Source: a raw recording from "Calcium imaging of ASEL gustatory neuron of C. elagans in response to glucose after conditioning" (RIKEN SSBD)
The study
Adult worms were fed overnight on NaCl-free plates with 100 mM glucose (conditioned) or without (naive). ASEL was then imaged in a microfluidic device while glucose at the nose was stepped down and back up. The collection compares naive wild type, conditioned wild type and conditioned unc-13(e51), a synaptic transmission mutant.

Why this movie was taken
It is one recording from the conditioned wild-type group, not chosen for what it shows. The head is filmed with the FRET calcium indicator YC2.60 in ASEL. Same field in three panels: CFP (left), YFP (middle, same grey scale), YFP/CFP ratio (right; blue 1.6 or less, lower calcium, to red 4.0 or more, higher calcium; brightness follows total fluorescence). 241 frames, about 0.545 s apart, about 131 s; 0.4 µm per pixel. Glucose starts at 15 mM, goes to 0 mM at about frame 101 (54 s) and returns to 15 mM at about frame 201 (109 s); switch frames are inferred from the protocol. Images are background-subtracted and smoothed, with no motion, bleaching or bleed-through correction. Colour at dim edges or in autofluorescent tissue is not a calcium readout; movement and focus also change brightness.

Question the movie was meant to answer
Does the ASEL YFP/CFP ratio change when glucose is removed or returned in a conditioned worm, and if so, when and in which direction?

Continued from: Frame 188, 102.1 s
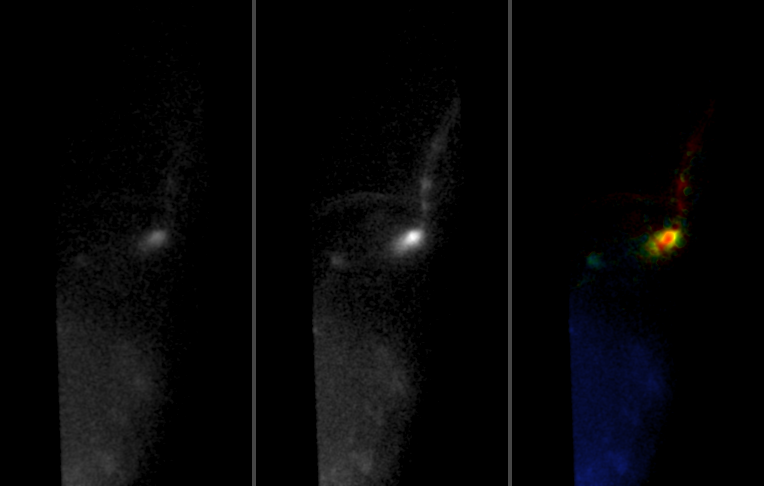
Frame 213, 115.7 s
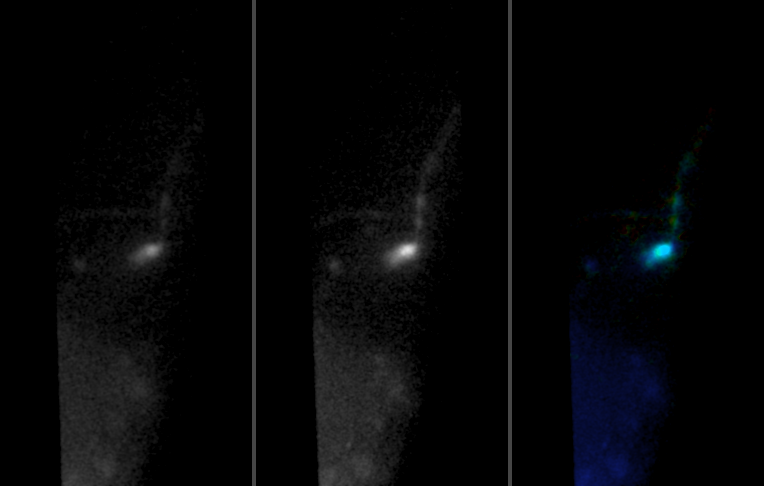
Glucose return is probably shutting down ASEL's sustained calcium entry. The soma ratio wavers between about 3.4 and 3.85 until 109.2 s, the inferred switch, then falls to roughly 3.35 by 110.3 s, 2.95 by 111.3 s, 2.5 by 113.5 s and 2.1 by 115.7 s. This drop is nearly twice the largest earlier fall and returns ASEL to the lower part of its pre-removal range. Soma CFP brightens while YFP dims, as expected when calcium leaves YC2.60, and the autofluorescent tissue stays low.

The steep start and slower tail, with a time constant of roughly 4 s, suit a sudden loss of entry followed by clearance; YC2.60's slow calcium release may stretch it. Glucose may close sensory channels in ASEL's cilium, or recruit inhibitory circuit input. Reversal within about a second of the switch strengthens the case that the high state depended on glucose's absence, although one trial cannot exclude coincidence.

The dendrite falls with the soma. The second labelled spot, which was high up to the switch, also falls over the same seconds, so shared input remains possible.

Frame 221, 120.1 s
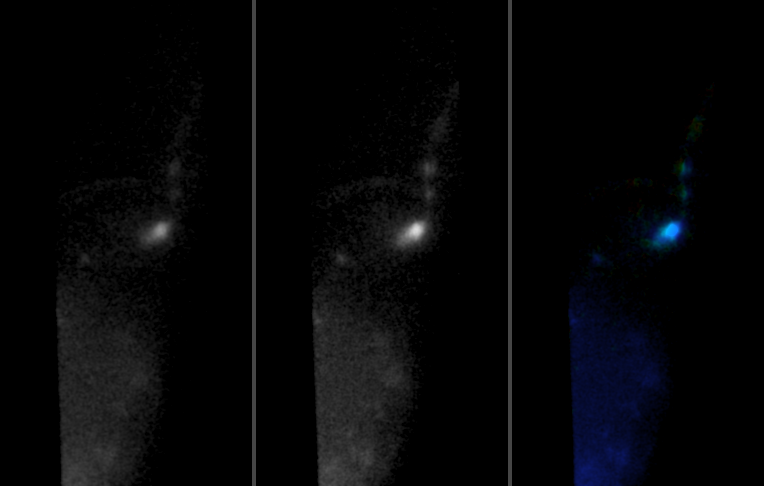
ASEL's calcium finishes its fall after glucose return and settles at the bottom of its range, so entry has probably dropped to a small resting trickle while pumps and exchangers clear what remains. The soma core eases from about 2.1 to 2.0 by 117.4 s, stays near there through 118.4 s, and is roughly 1.9 to 1.95 by 120.1 s. This slow tail, after the steep drop near the switch, fits calcium approaching a floor, with YC2.60's slow calcium release perhaps stretching it.

The floor matches the trough at 36.6 s, so ASEL shows no clear undershoot. The last small decrease coincides with a head advance and slightly softer focus, making it less secure, and the higher trailing rim is again probably misalignment.

No new rise appears about 11 s after return. That supports glucose suppressing the high state, but the earlier trough also lasted several seconds, so lasting silence is unproven. The second labelled spot stays low too, leaving shared input unresolved.

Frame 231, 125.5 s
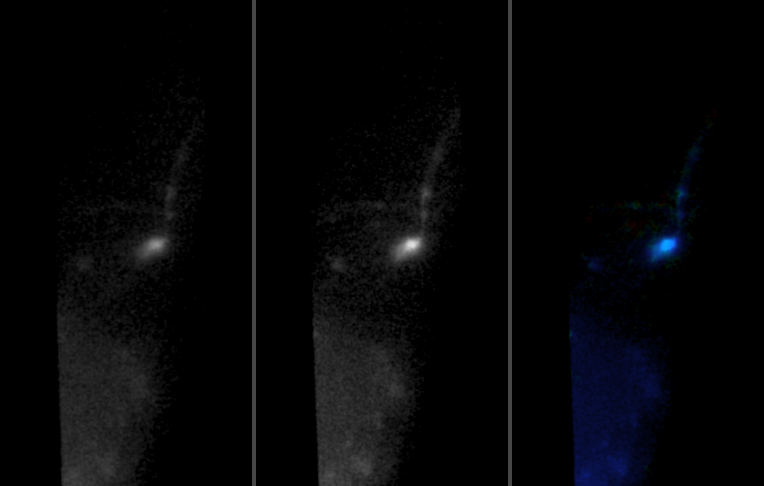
ASEL stays quiet about 16 s after glucose return, with the small calcium leak into the cell probably balanced by pumps and exchangers. The soma core holds near 1.9 to 2.0 throughout, and its slight lowering by 125.5 s is no larger than frame-to-frame variation. Both emissions remain clear as the head draws back a little, so lost signal does not explain the low reading.

ASEL has now been at or below about 2.1 for roughly 10 s, somewhat longer than its trough around 34 to 41 s. The absence of even a small background swing modestly strengthens the idea that restored glucose holds ASEL down, either through its sensory channels or through inhibitory input. It could also reflect a refractory state after long activity, such as inactivated calcium channels or calcium-activated potassium current.

The dendrite and second labelled spot also read low, but they are too dim to tell ASEL's own sensing from shared input.

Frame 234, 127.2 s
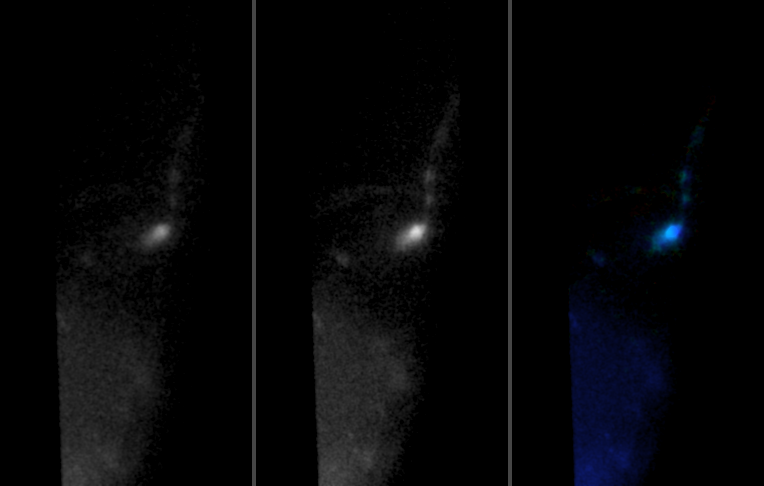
ASEL remains quiet about 18 s after glucose return, with no sign that its sustained calcium entry is resuming. The soma core stays near 1.9 to 2.0 through 127.2 s, while CFP and YFP both remain clear, so pumps and exchangers probably still balance a small leak.

The soma's trailing side reads somewhat higher from 126.1 s, but the core does not follow. The head is advancing by 126.6 to 127.2 s, so imperfect alignment of the two emissions is a likelier cause than local calcium entry. The dendrite's patchy ratio is too dim to show a signal arriving from the cilium.

Calm during head movement suggests that such movement alone does not necessarily trigger a rise in ASEL, at least in this state. It does not tell us whether restored glucose is suppressing the sensory pathway, recruiting inhibition, or simply coinciding with recovery after long activity.

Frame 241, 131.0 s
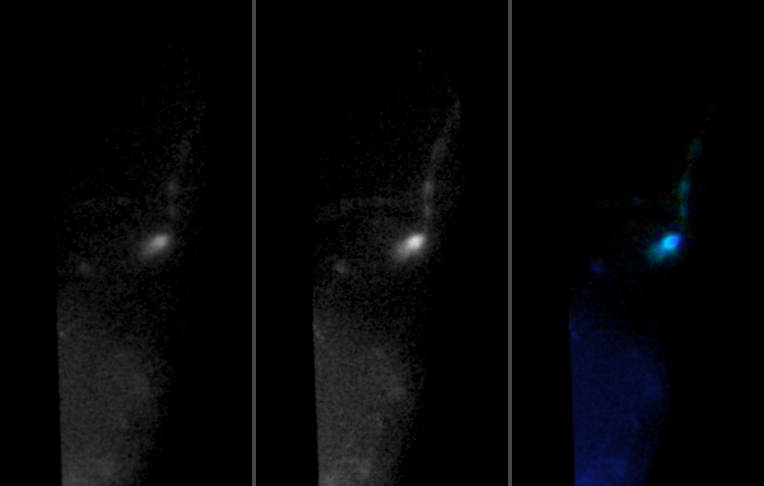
ASEL ends the recording near the bottom of its calcium range, about 22 s after glucose return, perhaps with a slight recovery of calcium entry. The soma ratio stays near 1.9 through 129.4 s, then edges to roughly 1.95 at 129.9 s and 2.05 at 130.5 s and eases slightly by 131.0 s. This could be a weak return of background activity, but it is only about 0.1 to 0.15, the head draws back over the same interval and the soma is uneven, so it is not a secure event. The second labelled spot shows no lasting rise.

For this conditioned worm, ASEL's ratio rose around glucose removal, stayed mostly high after two early dips, and fell steeply around glucose return. That is an OFF-like response to glucose, opposite in direction to ASEL's known NaCl response. Large swings before the step and a single trial limit certainty. Whether conditioning shaped the response, or synaptic input contributes, needs the naive and unc-13 recordings.

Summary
ASEL is a ciliated taste neuron. Its calcium reflects entry, probably through voltage-gated channels when it depolarizes, balanced against removal by pumps and exchangers; YC2.60 reports that balance as the YFP/CFP ratio. In steady 15 mM glucose the soma was never settled: it wandered between about 2.0 (36.6 s) and 2.8 (about 50 s), dropped to 2.45 at 51.9 s and drifted up again. It then jumped from 2.6 at 54.6 s, about the inferred removal, to 3.2 at 55.1 s and 3.5 by 56.2 s. It dipped to about 2.9 at 61 to 62 s and 2.7 at 67 s, surged to about 3.7 at 68.8 s, and stayed at roughly 3.4 to 3.95 until 109 s. After glucose return it dropped to 2.1 by 115.7 s and about 1.9 by 120 s, then stayed low, with a slight, insecure rise to 2.05 near 130 s. Opposing CFP and YFP changes, with autofluorescent tissue staying low, support real calcium changes. Whether glucose loss depolarizes ASEL through its own cilium or through circuit input remains unknown. ASE responses to NaCl persist without unc-13 or unc-31 and arise at the sensory ending (PMC6401061).

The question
Yes, probably: in this conditioned worm the ratio rises at glucose removal and falls at its return, an OFF-like response to glucose. Both changes begin within about a second of the inferred switches. The fall is large: about 3.7 at 109.2 s, 2.95 at 111.3 s and 2.1 at 115.7 s. The rise (2.6 at 54.6 s, 3.2 at 55.1 s, 3.5 at 56.2 s) exceeds the pre-step range in one half-second step, although a smaller upswing to 2.8 precedes it. Five comparison recordings support it: two naive worms, one conditioned worm and one conditioned unc-13 worm also jump in the first frame after the inferred removal. Another conditioned worm begins rising a few seconds earlier and falls before glucose returns. So the OFF-like rise does not seem to require conditioning or, in that one mutant worm, normal UNC-13-dependent release. One trial here, inferred switch times and uncorrected motion limit the answer, and this movie cannot show how conditioning changes the response.

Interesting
1. ASEL's calcium swings by 0.5 or more in constant glucose. This could be intrinsic excitability or circuit input. I am fairly sure the slower swings are real, though not of their exact size; similar wandering appears before the step in other recordings. Long recordings at constant glucose, in wild type and unc-13 (plus unc-31 for peptide release), would test the source.

2. ASEL's elevation dips twice, at 61 to 62 s and 64 to 67 s, then settles at its highest values from about 70 to 86 s. Adaptation of a first response followed by recurrent, perhaps regenerative, depolarization could explain this. I am confident of the dips, less so that they are typical: one of the other conditioned worms holds a flat plateau, while another drops and then surges again near 66 s. Repeated steps with verified solution timing, voltage recording and a cilium-localized cGMP sensor would help.

3. ASEL is quieter and lower after glucose return (about 1.9) than before removal (mean about 2.4), at the same concentration, and the dim second labelled spot also ends lower. The three comparison recordings of conditioned animals, including unc-13, also end lower than they began, whereas one naive worm ends near its pre-step mean and the other slightly below. This could mean a refractory state, shared inhibition or a raised baseline after conditioning; confidence is low, because there are few worms, only 22 s were recorded and bleaching is uncorrected. Longer recordings, varied removal durations, no-step controls and identification of the spot would distinguish these.

